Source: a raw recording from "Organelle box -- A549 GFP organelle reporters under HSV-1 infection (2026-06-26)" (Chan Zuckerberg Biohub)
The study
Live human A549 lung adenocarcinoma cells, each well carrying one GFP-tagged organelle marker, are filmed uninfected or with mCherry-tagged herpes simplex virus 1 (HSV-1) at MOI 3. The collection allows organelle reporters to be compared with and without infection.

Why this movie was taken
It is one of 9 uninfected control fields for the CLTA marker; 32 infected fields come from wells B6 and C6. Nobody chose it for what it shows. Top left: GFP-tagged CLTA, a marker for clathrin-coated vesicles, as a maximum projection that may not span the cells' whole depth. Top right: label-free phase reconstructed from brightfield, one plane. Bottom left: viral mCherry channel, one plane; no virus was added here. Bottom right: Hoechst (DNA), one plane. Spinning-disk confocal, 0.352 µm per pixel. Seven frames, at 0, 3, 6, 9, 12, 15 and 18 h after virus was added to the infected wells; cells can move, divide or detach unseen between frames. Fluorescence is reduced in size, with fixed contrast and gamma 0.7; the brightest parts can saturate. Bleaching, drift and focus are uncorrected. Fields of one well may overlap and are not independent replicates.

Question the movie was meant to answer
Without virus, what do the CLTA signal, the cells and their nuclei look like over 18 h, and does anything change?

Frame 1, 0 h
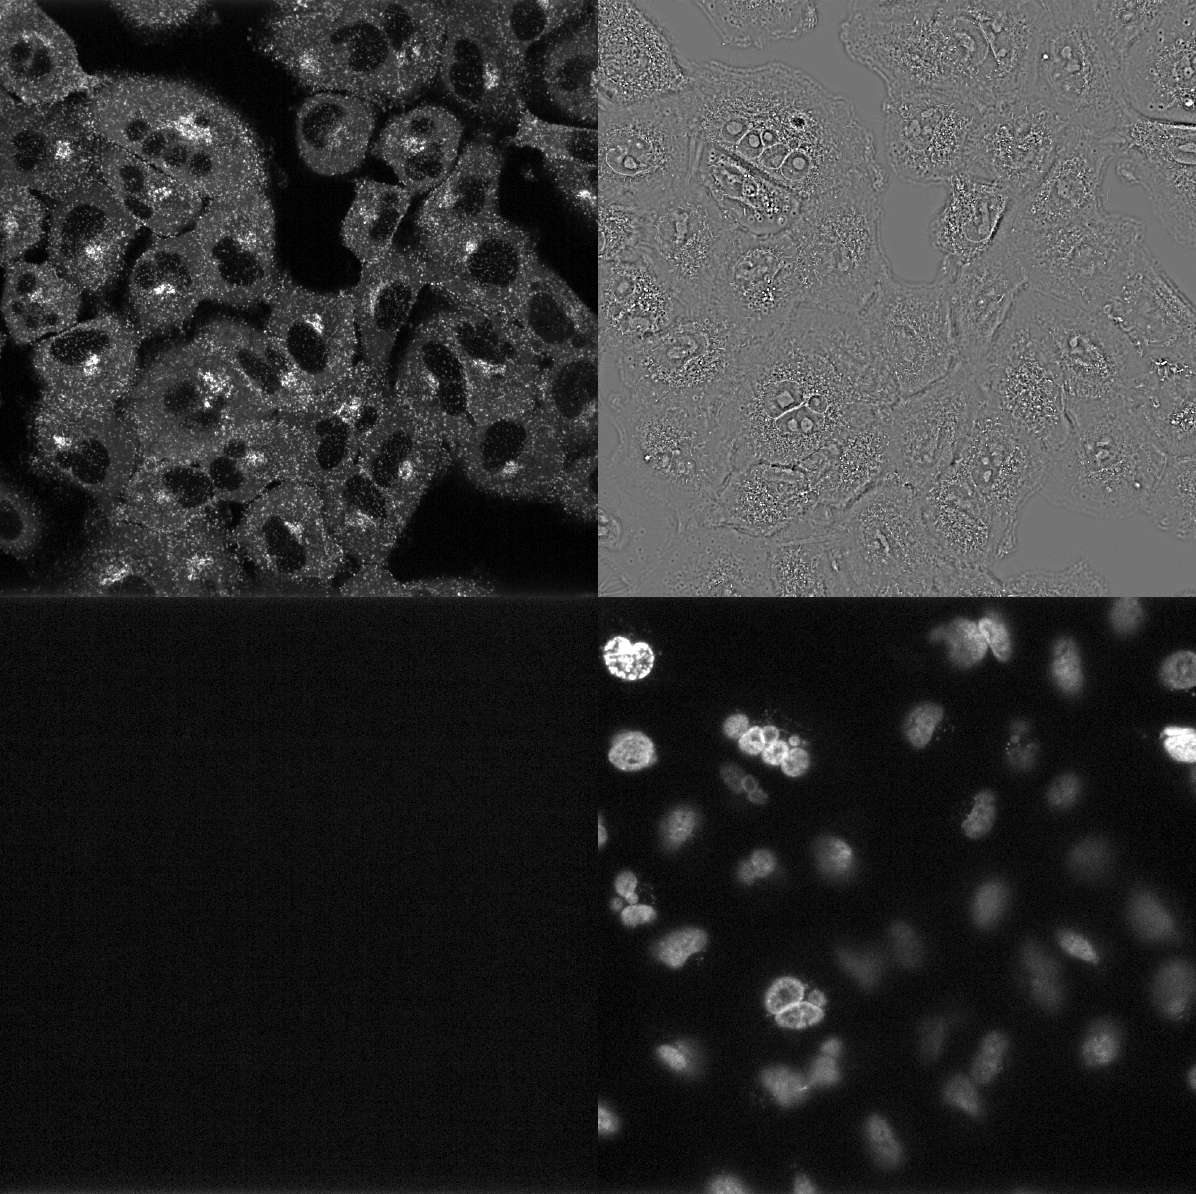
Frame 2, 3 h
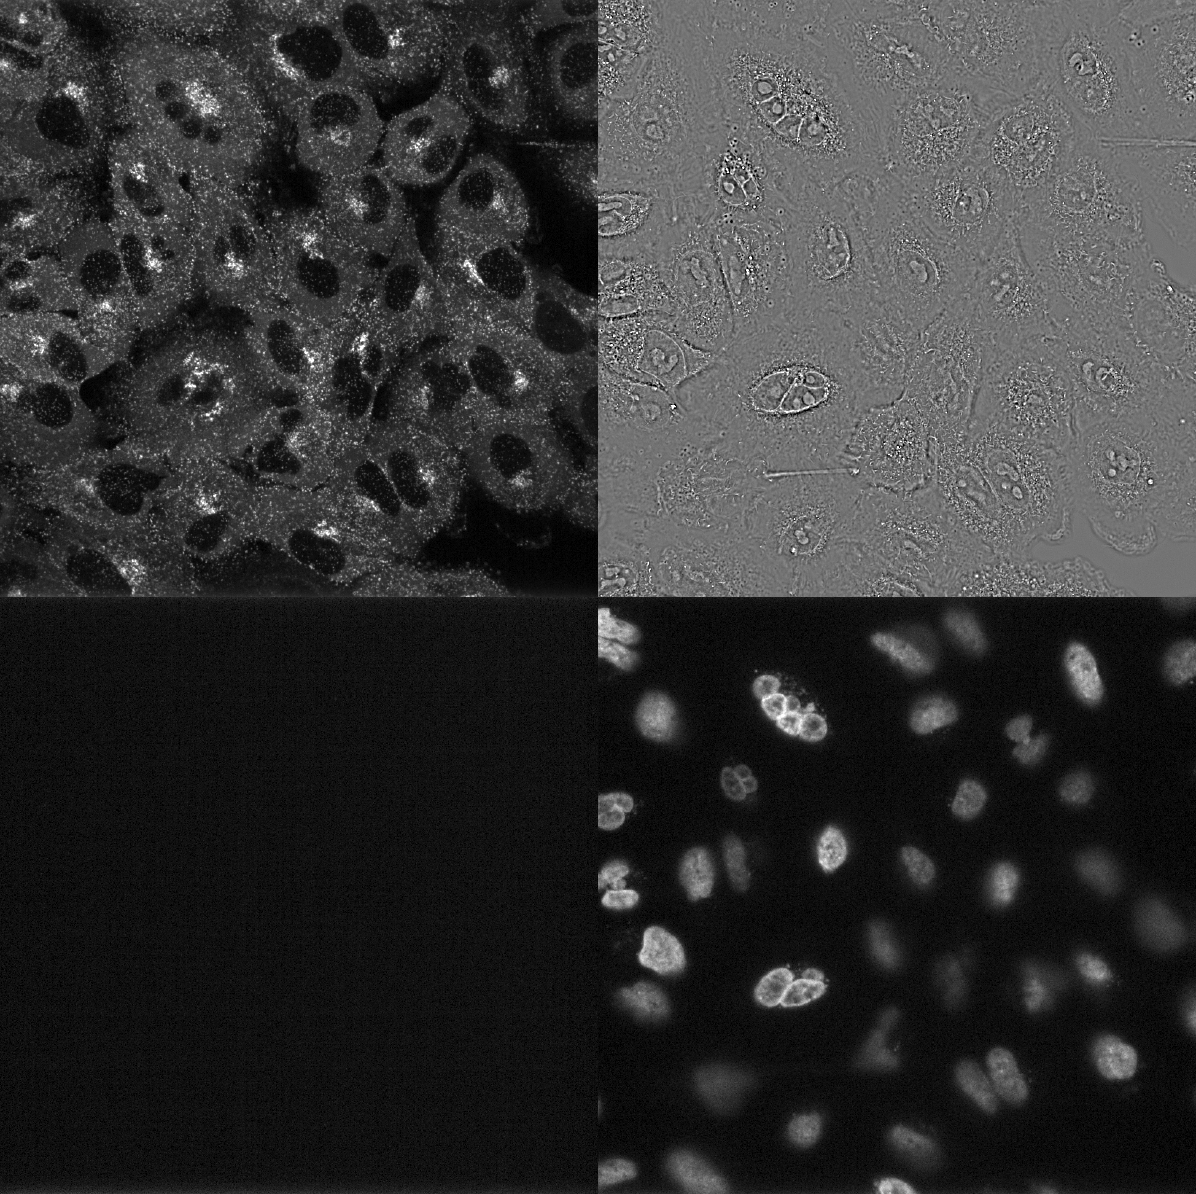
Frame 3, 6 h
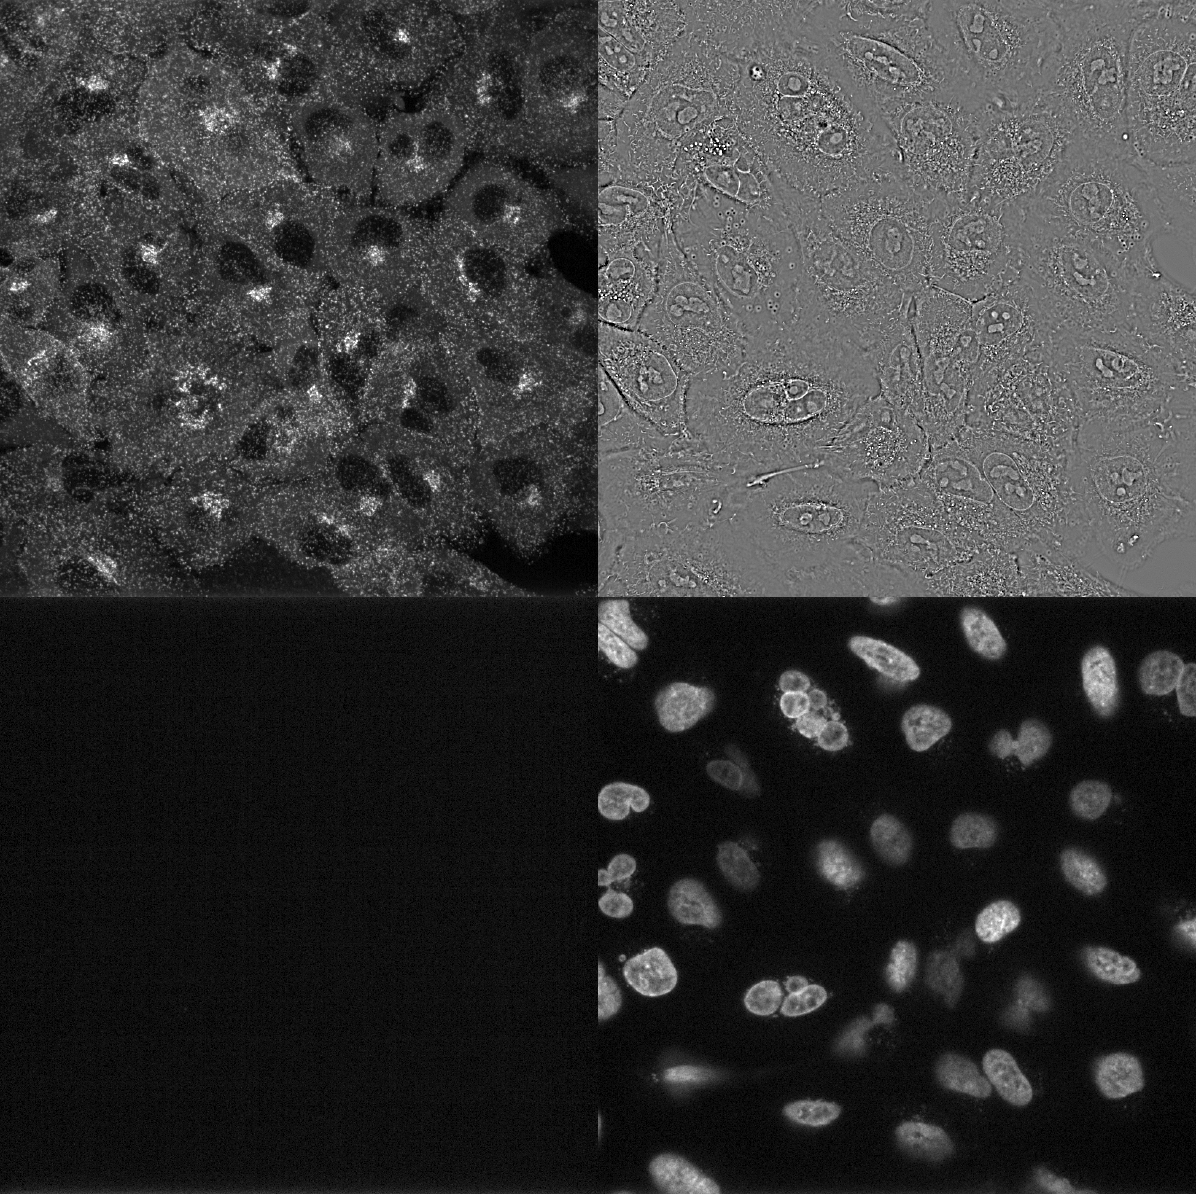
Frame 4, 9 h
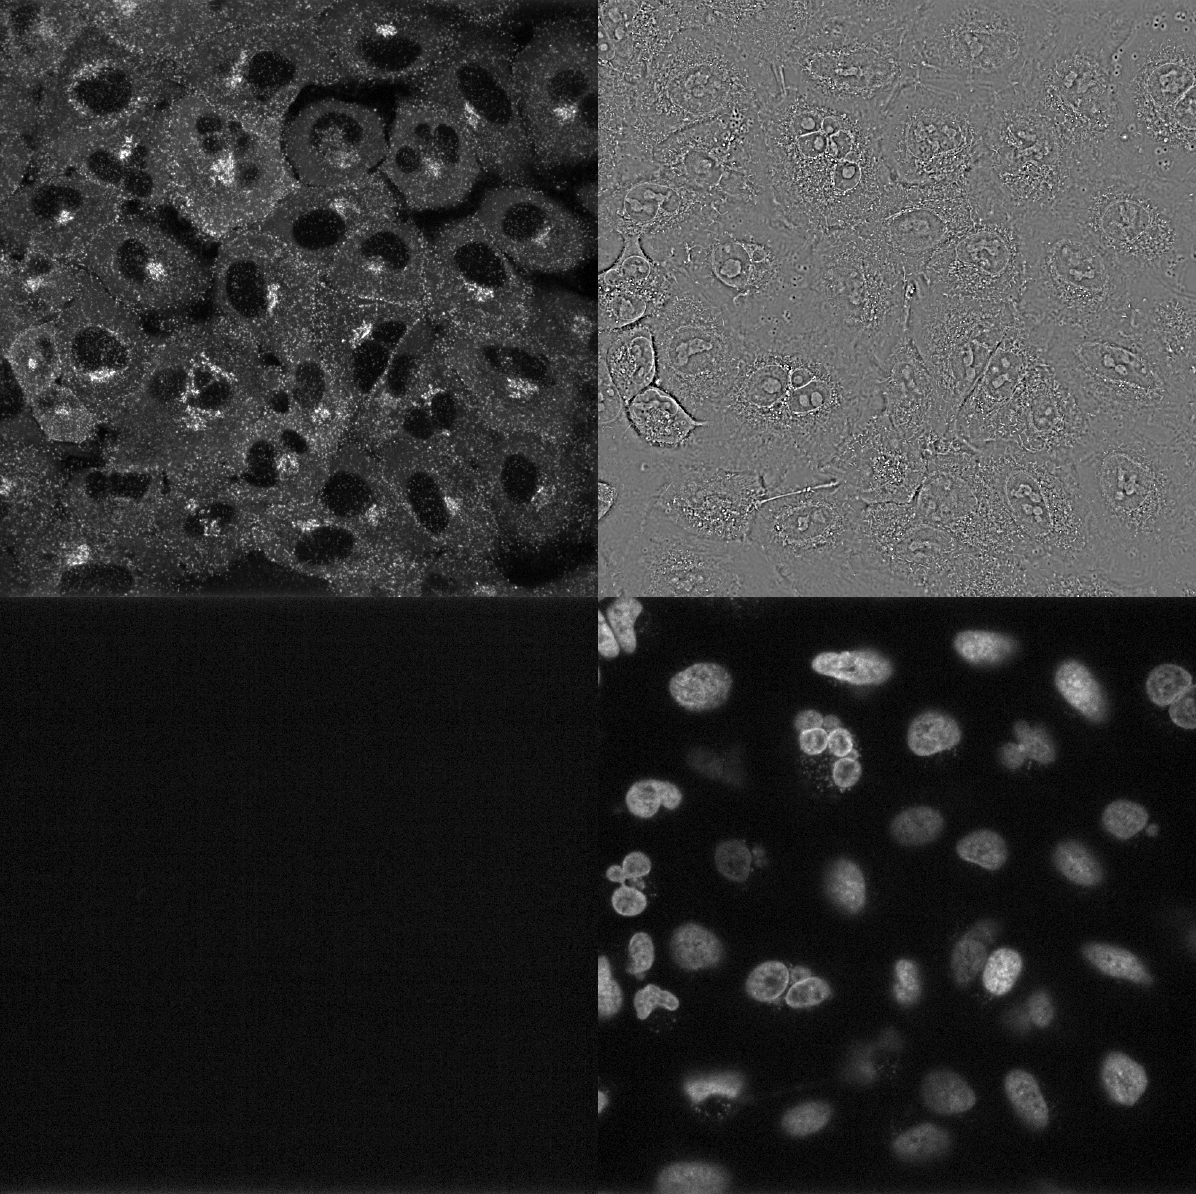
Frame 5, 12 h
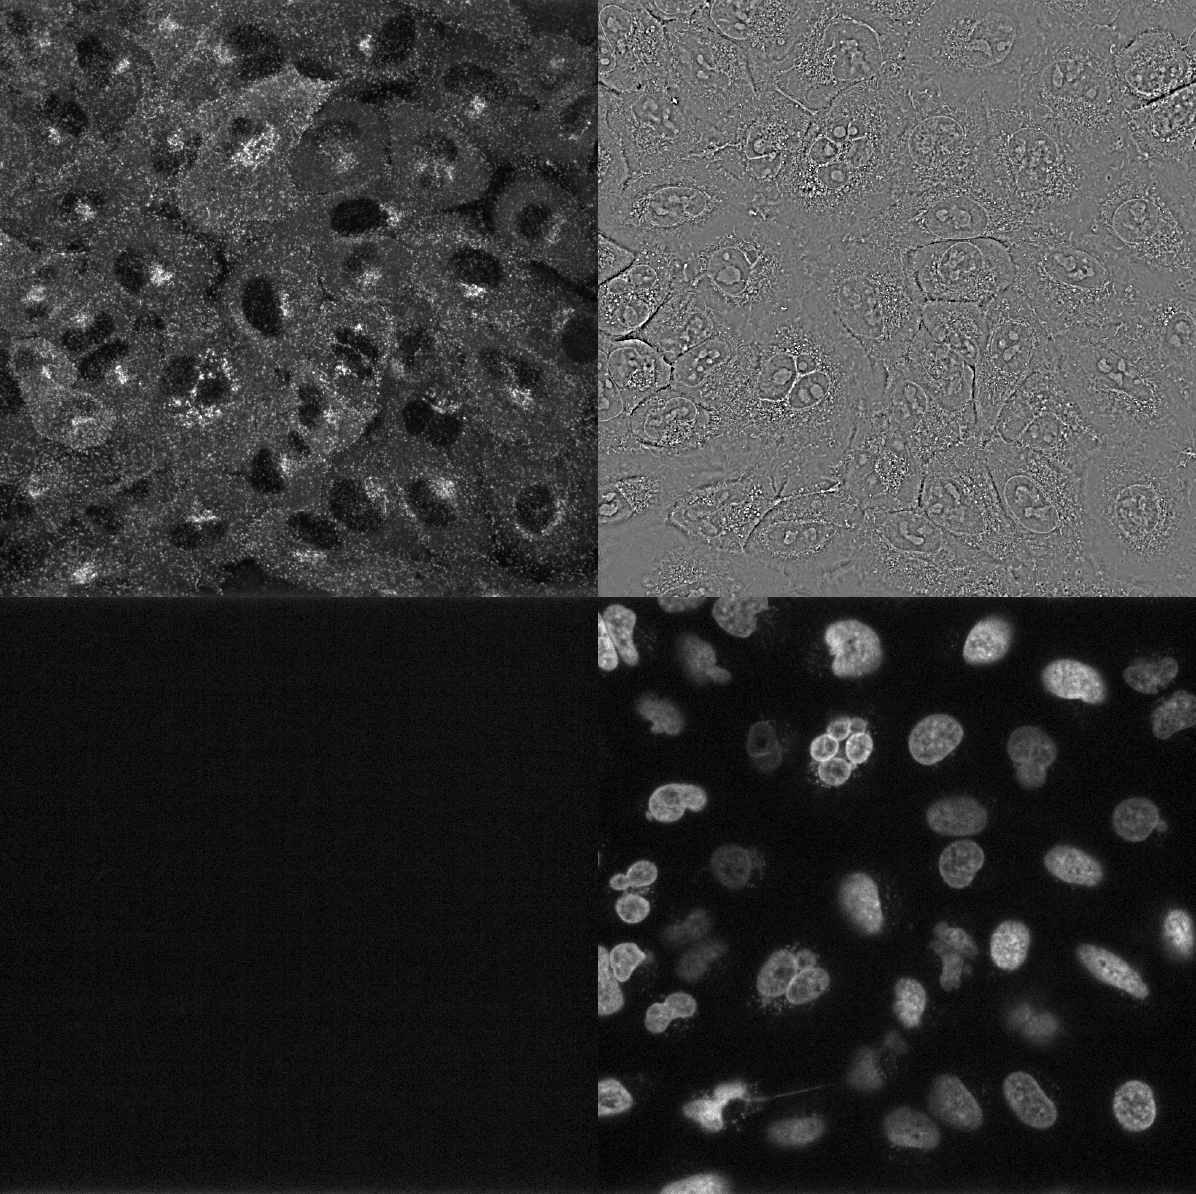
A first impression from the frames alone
Two multinucleate cells show opposite layouts: nuclei ring the CLTA cluster in one, while CLTA patches ring the nuclei in the other. Seen: the giant cell's nuclei go from a row (0-6 h) to an arc (9 h) and a tight ring (12 h) around its CLTA cluster, then loosen. The three-nucleus cell keeps CLTA patches outside its nuclear group from about 6 h to 18 h. Known: trans-Golgi and recycling endosomes usually gather at the microtubule-organizing centre. Inference: the giant cell may have one pooled centrosome cluster that draws nuclei inward. The other may have dispersed centrosomes or microtubules nucleated at the nuclear envelope, as in muscle syncytia. The two layouts could reflect different origins, such as failed cytokinesis versus mitotic slippage or fusion.

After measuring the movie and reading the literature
Clathrin compact in one multinucleate cell, scattered in another
Of two many-nucleated lung cancer cells, one keeps its bright clathrin signal mostly compact while its nuclei rearrange around or beside it, and the other's signal scatters around and between its nuclei from 3 h, but the opposite ring layouts are only brief and their cause cannot be tested in this movie.

The decisive tests cannot be run here. The movie has no centrosome, Golgi or microtubule marker, shows neither cell's origin, and pairs a projected GFP image with one Hoechst plane. The first reader's mechanism is therefore untested.

What is seen is narrower than claimed. In the giant cell the nuclei go from a row to a compact group (axis ratio 4.9 at 0 h, 1.6 at 12 h, 1.4 at 15 h). The CLTA centre has nuclei on all sides in 4 of 7 frames; at 0, 3 and 9 h it is beside the group. In two of the four, 6 and 12 h, most CLTA overlies the nuclear mask, so projection could have made the surround. The clearest case is 15 h, when CLTA lies as strands between nuclei. Nuclear spread stays at 7.5-9.6 µm, which gives little support to inward drawing.

In the three-nucleus cell CLTA begins on one side, spreads over several sides by 3-9 h and forms a crescent by 12-18 h. Its centre is inside the nuclear group in only 2 of 7 frames, and 19-40% of it lies over nuclei or in clefts. It does not steadily ring the nuclei.

What survives is compact versus scattered. Equal windows give 3.4-7.2 µm against 8.3-10.7 µm in 6 of 7 frames (3-18 h); at 0 h the cells match (4.9 and 5.0 µm), and the gap narrows at 18 h (7.2 against 9.2 µm). At a stricter threshold the giant cell's cluster also fragments at 12-15 h. This is one cell of each type.

Other fields of the same well contain two selected cells with central CLTA (A_6_6, A_6_8), one binucleate cell with CLTA on both sides at 0-3 h that becomes one-sided (A_6_4), and one one-sided binucleate cell (A_6_8). A further example was two abutting cells and is withdrawn. There was no census.

The likeliest account, about 65%, is ordinary variation in a central clathrin compartment with nuclei moving beside it. The link to TGN or centrosomes is established for animal cells in general, and inferred here. The nearest paper opened, PMC7725499, cites Golgi belts around nuclei in muscle and osteoclasts; PMC10425843 shows dispersal with extra centrosomes. In a limited search I found no report of CLTA layout in multinucleate A549 cells. What is left as new is a description of two cells, not two classes or two origins.

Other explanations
1. Two layout classes set by pooled versus dispersed centrosomes or nuclear-envelope nucleation (about 15%). For: compact/scattered contrast in 6 of 7 frames. Against: the three-nucleus cell was compact at 0 h, and each cell changes layout. Needs centrosome, microtubule and Golgi markers: cannot be run.
2. Projection and height as sole cause (about 15%). For: GFP is a maximum projection and Hoechst one plane; it could create the giant cell's apparent surround at 6 and 12 h. Against: it would not readily produce the difference in CLTA radius at 3-15 h. Needs the stacks.
3. Spreading from flattening, cell-cycle stage or stress in the three-nucleus cell (about 5% alone). For: radius 5.0 to 10.7 µm and nuclear mask 2243 to 3029 px, 0-15 h. Against or missing: no thickness or stage marker, and mask area depends on focus.
4. Different origin (slippage, failed cytokinesis, fusion): no birth event filmed, cannot be run; cannot be weighed separately from rival 1.

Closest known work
PMC7725499 (opened at matched passages), nearest: says the Golgi forms a belt around nuclei in myocytes, cardiomyocytes and osteoclasts, with a nuclear-envelope organising centre. Same: organelle around nuclei, including a multinucleate cell type. Differs: differentiated cells; here patchy CLTA, a transient spread, no centrosome marker.
PMC10425843 (opened at passages): centrosome amplification by PLK4 disperses Golgi and endosomes. Same: dispersal. Differs: induced, not a multinucleate layout.
PMC13672370 (opened): slippage, not failed cytokinesis, deforms nuclei through microtubules. Same: origin can affect nuclear form. Differs: tetraploid cells, no Golgi or clathrin in what I read.
PMC6199859 (opened at passages): polynucleated giant A549 cells after staurosporine, not in untreated cultures. Differs: drug, no organelle layout.
PMC8834581 (not opened; opening seen): Golgi-centrosome association in interphase.
Left as new: only the time-lapse description of CLTA in two multinucleate A549 cells.

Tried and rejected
Withdrawn: I had taken a pair of nuclei in A_6_8 at 12-18 h as a binucleate cell with two CLTA patches. At 9 h they are in two cells that then abut, so it is not a repeat.
Replaced: unequal windows by equal circles; this raised the giant cell's 18 h radius from 4.9 to 7.2 µm. The first 0 h giant value included a neighbour's cluster.
Outlier test: 739 segmented objects. Against 178 other large control objects the three-nucleus cell's CLTA radius is at the 38th-74th percentile and the giant cell's at the 15th-41st at 0-12 h. Large objects include touching neighbours and are repeated over frames, so this is a rough guide, not evidence that either cell is typical. Giant-cell values at 15-18 h mixed several objects and were not used.
Angular coverage was rejected because a cluster over the nuclear centre scores as surrounding.
Not run: a blind census of multinucleate cells, infected fields, centrosome or Golgi staining, z-stacks.

